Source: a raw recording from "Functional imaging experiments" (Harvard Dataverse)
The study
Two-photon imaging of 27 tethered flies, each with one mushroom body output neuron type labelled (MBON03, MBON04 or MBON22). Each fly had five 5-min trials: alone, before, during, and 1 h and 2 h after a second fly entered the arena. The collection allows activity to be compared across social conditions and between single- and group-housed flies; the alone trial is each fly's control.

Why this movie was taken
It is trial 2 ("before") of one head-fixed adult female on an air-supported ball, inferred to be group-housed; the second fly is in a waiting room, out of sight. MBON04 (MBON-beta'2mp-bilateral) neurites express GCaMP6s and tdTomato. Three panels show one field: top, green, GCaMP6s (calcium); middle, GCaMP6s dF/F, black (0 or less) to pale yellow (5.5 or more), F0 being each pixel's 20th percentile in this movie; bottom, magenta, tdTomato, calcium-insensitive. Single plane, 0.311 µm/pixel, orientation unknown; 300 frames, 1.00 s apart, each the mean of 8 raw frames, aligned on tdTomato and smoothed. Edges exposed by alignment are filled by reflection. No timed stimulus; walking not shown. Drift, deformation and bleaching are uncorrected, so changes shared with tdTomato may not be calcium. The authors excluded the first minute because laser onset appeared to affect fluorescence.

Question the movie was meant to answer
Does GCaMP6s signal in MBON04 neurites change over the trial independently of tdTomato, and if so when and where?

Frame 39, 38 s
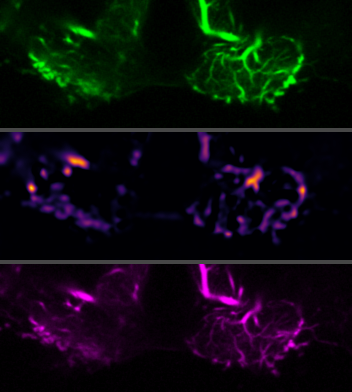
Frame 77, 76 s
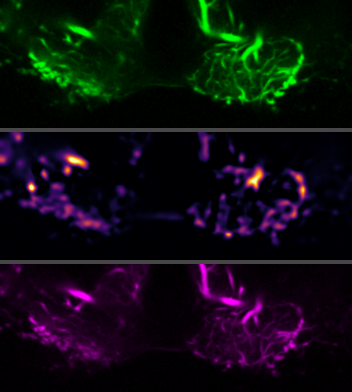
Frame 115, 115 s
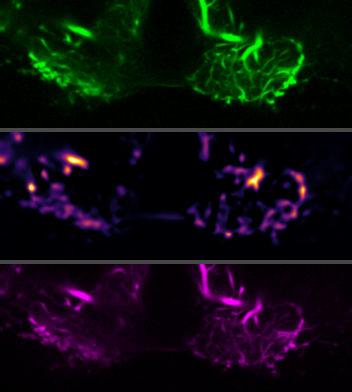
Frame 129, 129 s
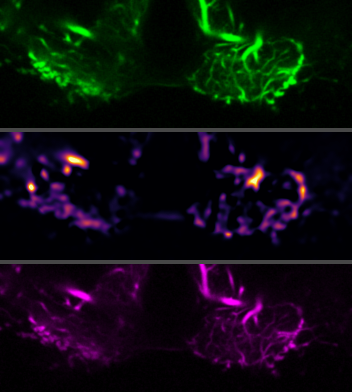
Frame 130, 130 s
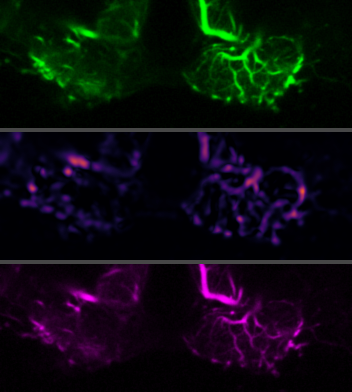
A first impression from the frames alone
MBON04 calcium moves between quasi-stable levels with fast bilateral transitions. Seen, as measured in the notes: GCaMP6s relative to tdTomato is high at 43-58 s, low at 60-74 s, high at 76-97 s, sags by 105 s and steps up at 108 s. Transitions take 1-3 s, while levels last 10-20 s. Moments with matching anatomy still differ, and repeated recovery excludes steady bleaching. Inference: MBON04 may follow a persistent internal or locomotor state, dopaminergic tone or recurrent drive, and not brief sensory events. The second fly is hidden, and the notes report similar fluctuations in all five trials, so the cause need not be social. A step-like form is more specific than noisy drift, but one movie cannot establish true two-state behaviour.

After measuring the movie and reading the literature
Memory-output neurons brighten together on both sides
In one tethered fly given no timed stimulus, the calcium signal of a memory-output neuron type rose and fell repeatedly by about 5-14% on both sides of the brain at once, and fast rises outnumbered fast falls, but whether the fly's movement drives this is untested.

First, what failed or could not be run. Discrete levels are not supported. The movement link is weak. No green control fly, ball speed or second fly was available, so cause is untested.

MBON04 is a mushroom body output neuron whose dense axons reach both sides of the brain. The first reader saw its calcium signal hold levels for 10-20 s and switch quickly on both sides.

The fluctuation is there. All five listed transitions appear in the GCaMP/tdTomato ratio of both arbors: +10/+14% at 41 s, -5/-7% at 59 s, +11/+14% at 74-76 s, a sag of 6-7% after 97 s and +5/+6% at 107 s. Focus is not the main cause: frame pairs matched for tdTomato structure keep the difference in six of six segments, 11.1 of 12.0% here. The pairs share few frames, so this is a check, not a significance test. A green gain change is unlikely, since the right side swings more in six of six segments, but dark areas also change by about 10%.

The form is not shown to be discrete. A switching model loses to the best autoregressive model in six of six segments. The test recovers a clean simulated two-level signal in 148 of 148 runs but a slow, noisy one in only 27%, so blurred states remain possible. Fast rises outnumber fast falls, 87 to 37 in total and 55 to 30 in low-motion frames. The asymmetry is clear in five of six segments, weak in 'alone', and nearly absent from green alone in three.

The cause is open. Mean brain motion is raised at 39 rises (p=0.004) and not at 23 falls. Yet only 16 of 39 rises have a motion spike against a baseline of 31%, and rises do not differ significantly from falls (p=0.28). Brain motion is also a poor stand-in for walking, and could itself distort the ratio. The fluctuation occurs when the fly is alone, so no social cause is needed. Steps before 60 s lie in the minute the authors excluded.

Could processing have made it? One-second averaging blurs transitions, so their true speed is unknown, and a single plane lets depth shifts in; rigid alignment leaves deformation. None of these predicts a same-sign ratio change in 98-100% of neurite pixels at matched anatomy. Display clipping can exaggerate percentages.

The nearest opened paper reports state-linked activity in bumblebee mushroom body neurons. What is new is modest: one fly, one neuron type, five movies. The deposited ball-speed traces would test the movement link.

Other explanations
1. Discrete state switching. For: fast steps at 41, 59, 74, 107 s; it beats a Gaussian AR1 in this window. Against: loses to the best AR model in 6/6 segments; a clean simulated telegraph was recovered in 148/148 runs. A slow, noisy telegraph was recovered in only 27%, so a blurred version is not excluded. About 0.12.
2. Focus or deformation. For: tdTomato pattern changes at two rises (r 0.87, 0.91); tdTomato components predict part of the ratio (block-CV R2 0.11-0.34); increments of ratio and tdTomato correlate 0.24-0.40; motion is raised at rises; rise/fall skew shrinks in low-motion frames in 5 of 6 segments. Against: matched pairs in 6/6 segments, uniform sign. About 0.10 as main cause; it may sharpen some rises.
3. Green detector gain or leak. For: dark and bottom areas change about +10%, like the arbors. Against: right swing larger in 6/6 segments; regions range 6-16%. Scattered light and residual trunk saturation blur both arguments. About 0.05.
4. Bleaching: cannot produce recoveries; it may add to slow drift, notably in 'alone' (ratio vs tdTomato r -0.71).
5. Laser onset: may contribute before 60 s, the excluded minute, which holds the 41 and 59 s steps; the 74 and 107 s rises do not depend on it.
6. Dopaminergic tone, recurrent drive, internal state: untested.

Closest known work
Nearest opened: PMC7606933, bumblebee mushroom body extrinsic neurons change spiking with behavioural state and walking speed. Same: ongoing, stimulus-free activity changes in this broad class. Differs: species, spikes, unidentified cells, behaviour measured. Left as new: only that MBON04 in one fly shows bilateral ongoing fluctuation with more fast rises than falls.
PMC8354444 (opened): model paper stating that fly dopamine neurons fluctuate without overt reinforcement and correlate with movement/quiescence transitions (its ref. 33, not opened). Differs: DANs.
PMC4273437 (opened): sparse beta'2mp dendrites, dense bilateral axons; no activity.
PMC4416108 (opened by keyword): M4/6 neurons; my keywords hit only the reference list.
PMC5800849 (abstract only): persistent aSP13 activity in an M6-aSP13 loop; other cells, courtship memory.
PMC4732734: tried, not in the collection.

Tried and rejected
- Hidden Markov levels with independent noise: improve with every level added up to 4, never beat AR.
- Switching AR, 2 or 3 levels: not the best model in any segment.
- Focus as main cause: weakened by matched pairs in 6/6 segments.
- Motion as a continuous predictor of ratio: r only -0.30 to +0.15.
- Motion as the cause of rises: not established; rise-versus-fall p=0.28.
- Asymmetry as a general rule: green alone has skew near 0 in three segments (before 12-128 s 0.10, alone 0.00, 2 h 0.08), so it partly depends on dividing by tdTomato (skew -0.60 to 0.50).
- Spatial reproducibility (block r 0.53-0.94): not used, as focus or clipping could give it.
- The 130 s focal jump was not pooled across.

